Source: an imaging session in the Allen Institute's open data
# A motor cortex neuron that earns water without waiting for the signal

For half an hour, one neuron near the surface of a mouse's motor cortex controlled a water spout. A tone opened each trial, and the neuron had ten seconds to bring the spout to the mouth. It succeeded on 57% of trials, yet it showed no detectable response to the tone.

The neuron's successes rode on slow waves of activity that came about once a minute. It shared them with a few neighbours, which were its partners before the main training began. Late in the session it went on delivering the spout, more slowly, while the mouse sometimes left it unlicked. In this one session in one mouse, activity the cortex already produced would have earned about half the score, and a small brightening of one cell looked like learning.

## The circuit and the experiment

Neurons in the upper layers of motor cortex excite one another and receive input from the thalamus, other cortical areas and the brain's arousal systems. Normally no single cell decides whether an action succeeds. A brain–computer interface makes one cell decisive, so one can ask how the brain finds it and drives it.

In other mice trained on this task, the chosen neuron raises its activity within tens of trials, more than most of its neighbours do. Local connections also change, especially those of neurons active before the trial starts (Daie and colleagues, 2026, bioRxiv preprint). In that work the experimenters deliberately chose cells that were active but responded weakly to the tone.

Here, 16 hand-picked cells were followed at 19 frames per second, about 125 micrometres deep in the primary motor cortex of a head-fixed female nearly six months old. She carried the red calcium indicator jRGECO1a under the Thy1 promoter, so the cells are presumably excitatory neurons at the top of layer 2/3. Her noradrenaline axons had also been targeted with a green indicator, but no trace is identified as an axon. How much earlier training she had is unknown. Activity below means fluorescence as a percentage above a cell's running baseline, uncorrected for light from surrounding tissue, and changes are given in percentage points.

When the controlling cell's fluorescence exceeded a threshold, about 80% above its resting level, the spout stepped forward 0.1 to 0.4 seconds later, faster for a brighter signal. Nine steps covered the six millimetres needed for a hit, and a lick then released water. After a reward, the next trial waited until the cell had dropped below threshold for 0.2 seconds. The spout withdrew just before each tone.

The day began with a false start. The first cell given control earned one reward in 27 completed trials, spread over two short blocks. Between those blocks a second cell had a five-trial tryout at an easier threshold and won all five. This second cell, called the controlling neuron from here on, then ran the main block of 183 trials in 32 minutes and scored 104 hits. In that block it produced eight large bursts a minute, each lasting a little over a second. The rejected cell produced fewer than two.

## 1. Hits ride on slow waves of activity

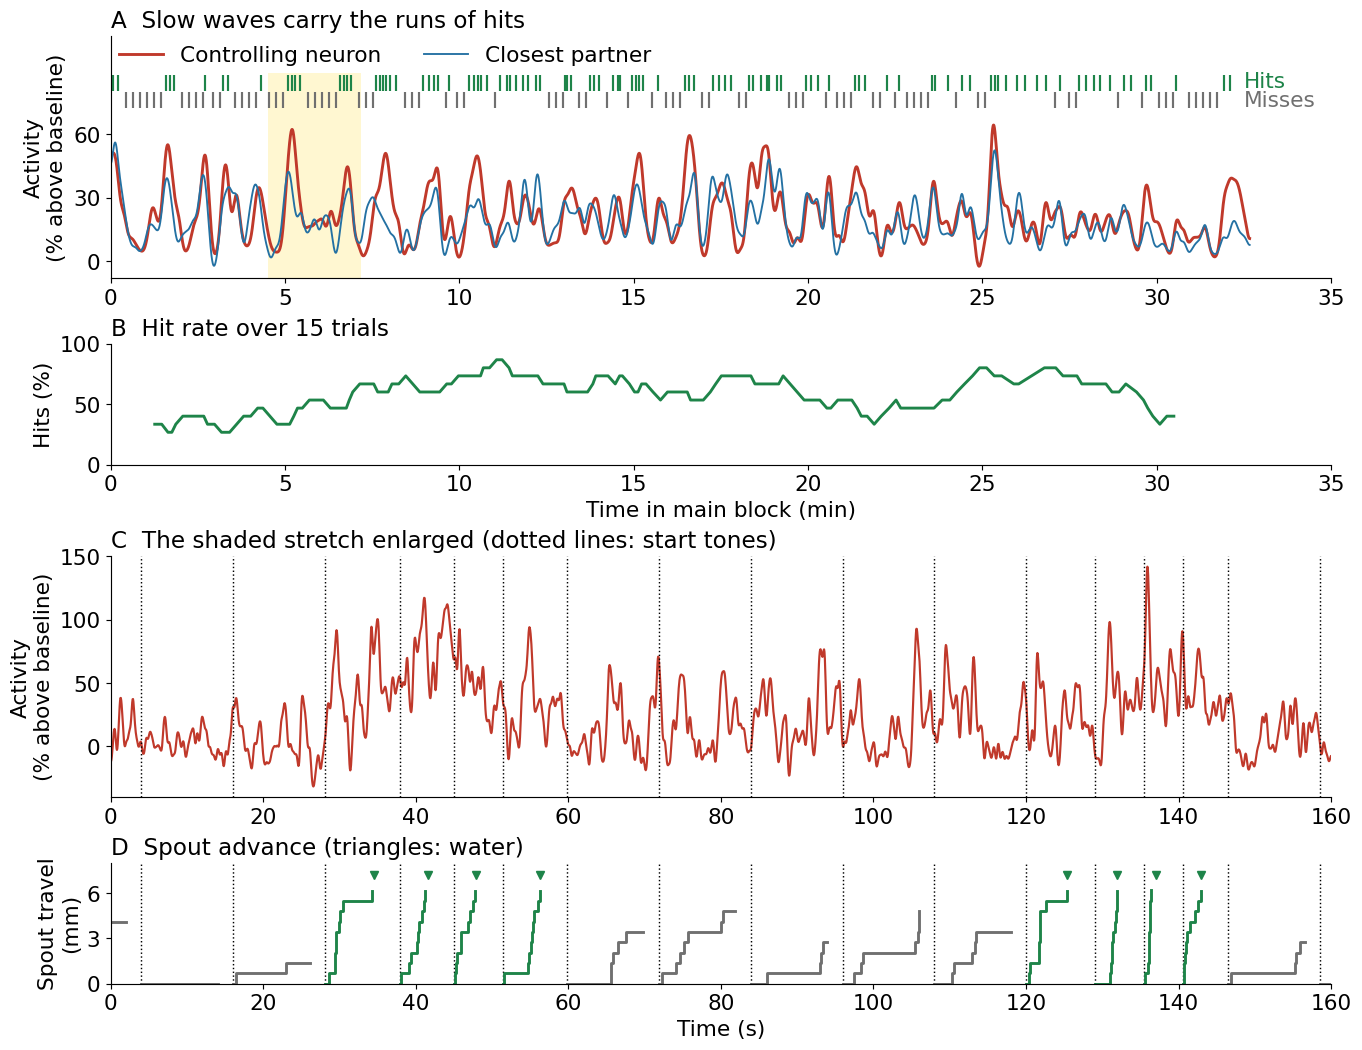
The controlling neuron's bursts came in clusters. Smoothed over several seconds, its activity rose and fell in 29 waves, typically 57 seconds apart and 22 seconds wide (panel A). It climbed from about 7% above baseline in the troughs to 39% at the crests. Fluctuations slower than 20 seconds made up 38% of its second-to-second variance. The number of waves depends on the smoothing, and they were no more regular than slowly varying noise would be, so they do not amount to a rhythm.

A wave outlasted a trial, and success came in streaks. A hit followed a hit 68% of the time and followed a miss only 42% of the time. Panels C and D show one crest producing four hits, a trough producing five misses, and the next crest producing four more hits.

The neuron's state before the tone gave some warning of the outcome. When it started in the most active third of its range, 69% of trials succeeded, and those hits took a median of 3.2 seconds. From the least active third, 48% succeeded and took 6.2 seconds. This forecast overlapped with the streaks: it held weakly after a miss and added little after a hit.

The waves probably reflect the state of the whole animal. They coincided with periods when the brain jiggled more under the microscope, a rough sign of body movement (correlation 0.43, against a chance range of under 0.2). A weaker link remained well away from rewards. Other work shows that mice drift between performance states that can be predicted from pupil size and fidgeting (Hulsey and colleagues, 2024, Cell Reports). Noradrenaline and acetylcholine axons carry such state signals widely across the cortex (Collins and colleagues, 2023, eLife). That they drive these waves is a guess, because no pupil or body measurements were available.

## 2. The neuron ignores the tone, and the task lets it

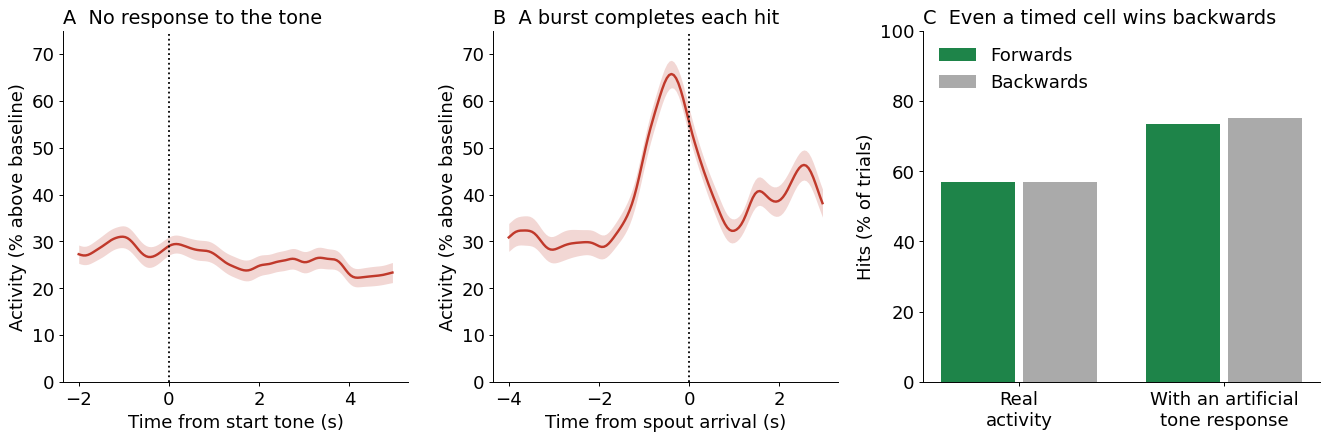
In the 1.5 seconds after the tone, the controlling neuron's activity changed by −1 point, with a 95% margin of 4 points either way (panel A; shading shows standard errors). No consistent response grew with practice. It may have been picked for this indifference, but the tone barely moved the other cells either. The clearest response was a rise of 6 points in the first half second.

Just before the spout arrived, by contrast, the controlling neuron rose by 28 points (panel B), and half of the spout's steps came in that last second. This looks like a purposeful final push, but the rules guarantee it: the spout can only arrive when the cell is active.

The spout was listening two-thirds of the time and added up activity over as much as ten seconds, so it mainly rewarded amount. A simulated spout, tuned to give the real number of hits, reproduced the outcome of 92% of individual trials. With the neuron's activity slid to arbitrary times or played backwards, it still gave 56% hits, against the real 57%. This says more about the task than about the mouse's effort. An artificial tone response of 40 points for two seconds lifted hits to 74%, and that well-timed activity also won 75% backwards (panel C).

Timing still had something to offer. Half of the neuron's above-threshold output fell in the third of the time when the trial was closed, partly because hits end in mid-burst. Saved for the next trial, that output would have raised the hit rate to about 69%.

## 3. The neuron bursts with its neighbours, four most clearly

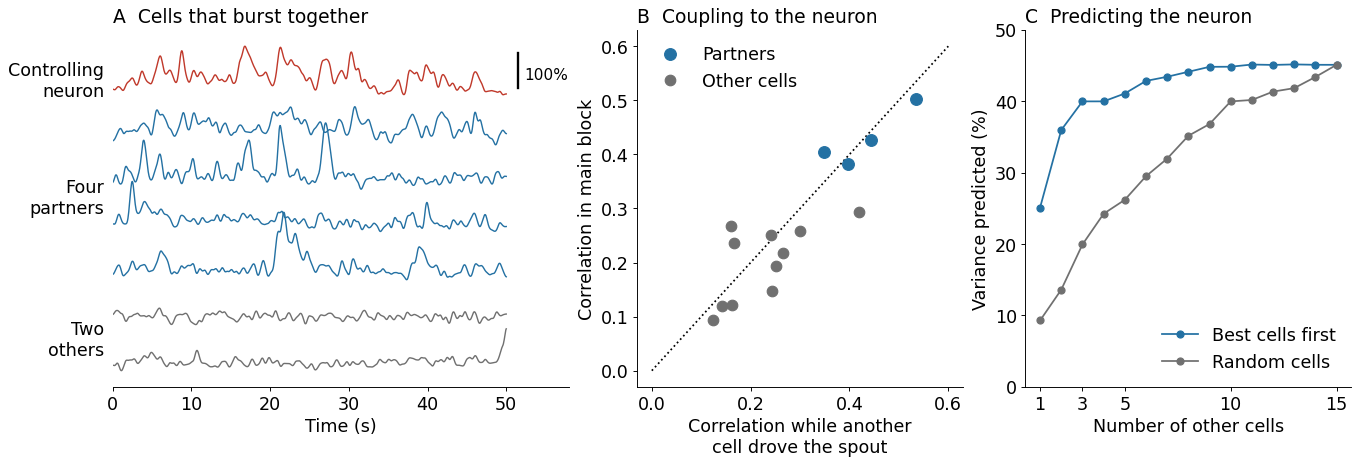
The 16 cells were loosely coupled overall. The average pair had a correlation of 0.15 on a half-second scale, and the strongest shared pattern held 21% of the variance. Four cells, called partners here, followed the controlling neuron most closely, with correlations of 0.38 to 0.50, against 0.09 to 0.29 for the other eleven. They shared its slow waves too (0.52 to 0.72). None led or trailed it by as much as one frame, about 50 milliseconds.

The partners are the top of a continuum. They were among the cells with the cleanest signals, and allowing for measurement noise closes the gap: 0.49 to 0.63 for the partners, 0.12 to 0.47 for the rest.

A few cells were enough to read out much of what the controlling neuron was doing (panel C). The best partner predicted 25% of its variance in held-out stretches of the recording. Three cells predicted 40%, and all fifteen 45%. It took about ten randomly chosen cells to match the best three.

The average hit was accordingly a group event. Just before the spout arrived, 14 of the 15 other cells brightened, the four partners by 12 to 22 points. The partners also rose, by about 13 points on average, at bursts that fell seconds away from any arrival.

Some of this sharing is probably light from surrounding tissue, or movement. Brain motion predicted a tenth to a quarter of the controlling neuron's variance, depending on the measure. After discounting motion, task events and the signal common to eight weakly coupled cells, the partners' correlations shrank to between 0.20 and 0.32. They were not duplicate views of one cell, since each had its own events (panel A) and nearly independent frame-to-frame noise. Common input, perhaps reinforced by local excitation, is the simplest explanation. Calcium signals are too slow to tell those two apart.

## 4. The partnership is older than the day's training

For about five minutes in the opening blocks, the future controlling neuron was recorded while the spout obeyed a different cell, and almost no water was delivered. Its average correlation with the four partners was then 0.43, and was as high before its tryout. In the main block, with a hundred rewards riding on its activity, the average was again 0.43. The pattern of strong and weak coupling across the fifteen cells carried over (correlation 0.88; panel B above), though the cells' differing signal quality contributes to that.

This session's rewards therefore neither created the coupling nor freed the controlling neuron from it. The rejected first cell was itself one of the four partners. It probably failed because it produced large bursts too seldom. Its spout settings were also harsher, but under the controlling neuron's it would still have won only about one trial in six.

This fits earlier reports, summarised by Daie and colleagues, that correlations in motor cortex largely survive rapid learning. It does not exclude the selective changes in connections that they found, which fifteen pairs of cells could easily miss. The coupling could also have been shaped by training on earlier days.

## 5. A small brightening of the cell buys many more hits

In the opening blocks, when it had no control, the neuron's activity would have won 8 of 28 trials under the final rule. In the main block it won 37% of the first 30 trials and 64% of the next 90, and rewards rose from 2.1 to 4.0 a minute. The gain is only suggestive: allowing for streaks and for choosing the periods after seeing the data, chance would produce one as large about one time in eight. Over the last 63 trials the hit rate was 56%, and the median hit took 6.5 seconds, against 3.5 at the start.

The change in the cell was small. Its mean fluorescence rose by 9% from the early to the middle period, which lifted its time above threshold from 9% to 14%. That was the largest rise among the 16 cells. The typical neighbour changed by −1%, and the four partners dimmed by 1 to 9%. So far this resembles the selective learning seen in other mice.

But the neuron's floor, its brightness in its quietest moments, rose by 8%, so relative to its own baseline it was no more active than before. Scaling the whole signal back by that much cuts the replayed hit rate of the middle period from 64% to 41%, about the same as the 43% replayed for the early period. Lowering only the floor, with the bursts left their size, gives 53%. A fixed threshold turned a slight lift into a large gain in water. The floor then stayed up to the end, while time above threshold fell back to 10%.

Steady extra firing would produce such a lift, and would suit a task that mainly rewards amount. Optical drift could produce it too. Two uninvolved cells brightened by 6% over the same period, and three by more than 20% late in the block. Against drift, the focus moved only about one micrometre on average between the first two periods, and a later refocusing of three micrometres changed this neuron's floor by under 5%. The neuron could also already reach high levels. It spent 21% of its rewarded tryout above the final threshold, against 7% and 4% in the blocks on either side, though that minute may have caught a single wave. The improvement is compatible with learning but does not establish it.

## 6. The neuron stays active while the mouse drinks

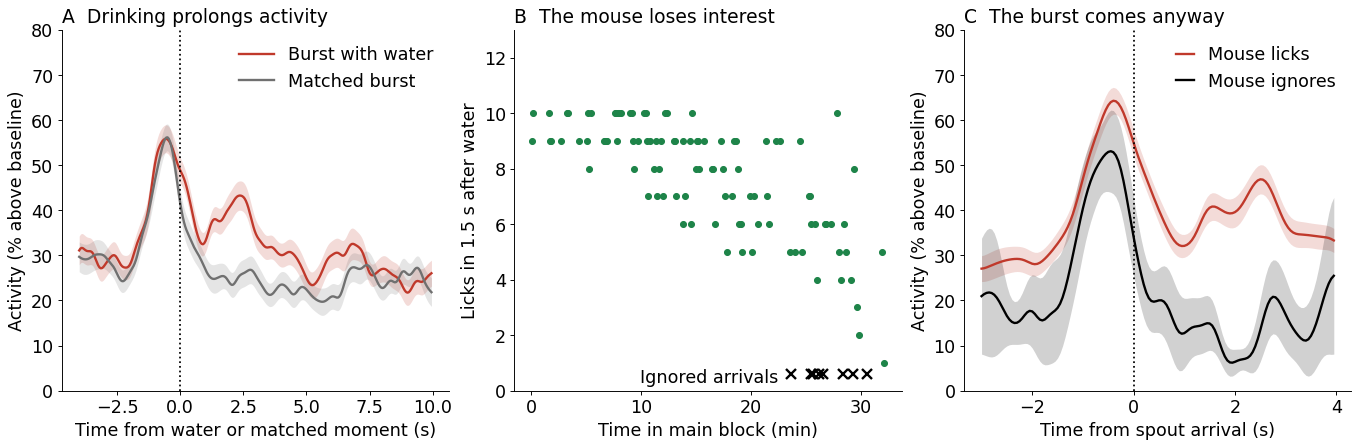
The controlling neuron did not fall quiet once it had won. Between half a second and four seconds after water, it stayed 36% above baseline. After bursts of matched size and recent history that brought no water at that moment, it averaged 25% (panel A). Discounting brain motion left 5 to 7 points of this difference, which was gone by about eight seconds. Two of its partners showed the same prolonged activity, 5 to 8 points above their matched levels.

The rest of the field said little about drinking. One cell rose by 16 points and two dipped by 3 to 6 points in the first two seconds, but those effects could not be separated from the brain motion that accompanies licking. All sixteen cells together told drinking from a matched burst in 72% of held-out events. Brain motion alone did at least as well, at 79%, so this is weak evidence for any dedicated reward signal.

Mouth movements, posture or the arousal of getting water could each supply the extra drive. Because the next tone came only three to four seconds after a reward, its tail could reach the next trial. A plausible guess is a weak feedback loop, in which a burst brings water, drinking sustains the neuron, and the next hit comes more easily. The slow waves may thus be partly a product of success as well as its cause.

## 7. The neuron keeps delivering, more slowly, as the mouse loses interest

For most of the session the mouse followed the spout closely. On two-thirds of hits her tongue touched it before it had quite arrived, and water typically came 0.15 seconds after arrival. Her eagerness then faded. Licks in the 1.5 seconds after water fell from 9.5 for the first 25 rewards to 5.7 for the last 25 (panel B). She had collected each of the first 79 hits within two seconds. She left 8 of the last 25 waiting longer, and never collected three of them.

The controlling neuron still won 61% of these last 41 trials, the same share as in trials 31 to 142. But its hits took a median of 7.2 seconds instead of 4.4, and its average activity slipped from 25% to 20% above baseline. Its raised floor, at a time when most of the field was brightening, helped to hold the score up.

On the eight ignored arrivals the neuron reached 50% above baseline, compared with 57% on the others, with no lick detected in the surrounding seconds (panel C). Some burst was required for any arrival, so this shows only that bursts did not depend on licking the spout. The activity after arrival did go with licking. It averaged 14% above baseline when the mouse ignored the spout and 38% when she drank. Against other late trials alone (32%), the difference was only marginal, and eight events are few.

Satiety is the likely cause of the fading interest. The neuron's drive seems to have weakened alongside it without disappearing. Since the mouse still drank 22 of the last 25 offers, the session cannot say how much of that drive came from thirst.

## What this circuit seems to be doing

The measurements show a frequently active neuron, stably coupled to several neighbours, that waxes and wanes over tens of seconds and is indifferent to the start of a trial. The best guess is that these cells report or help produce spontaneous movement and arousal, and that the interface harvested this activity. Any learning appears to have been a small rise in one cell's level, added to that background. Recording the body and the noradrenaline axons alongside these cells would help show whether the mouse was steering the waves or simply benefiting from them.

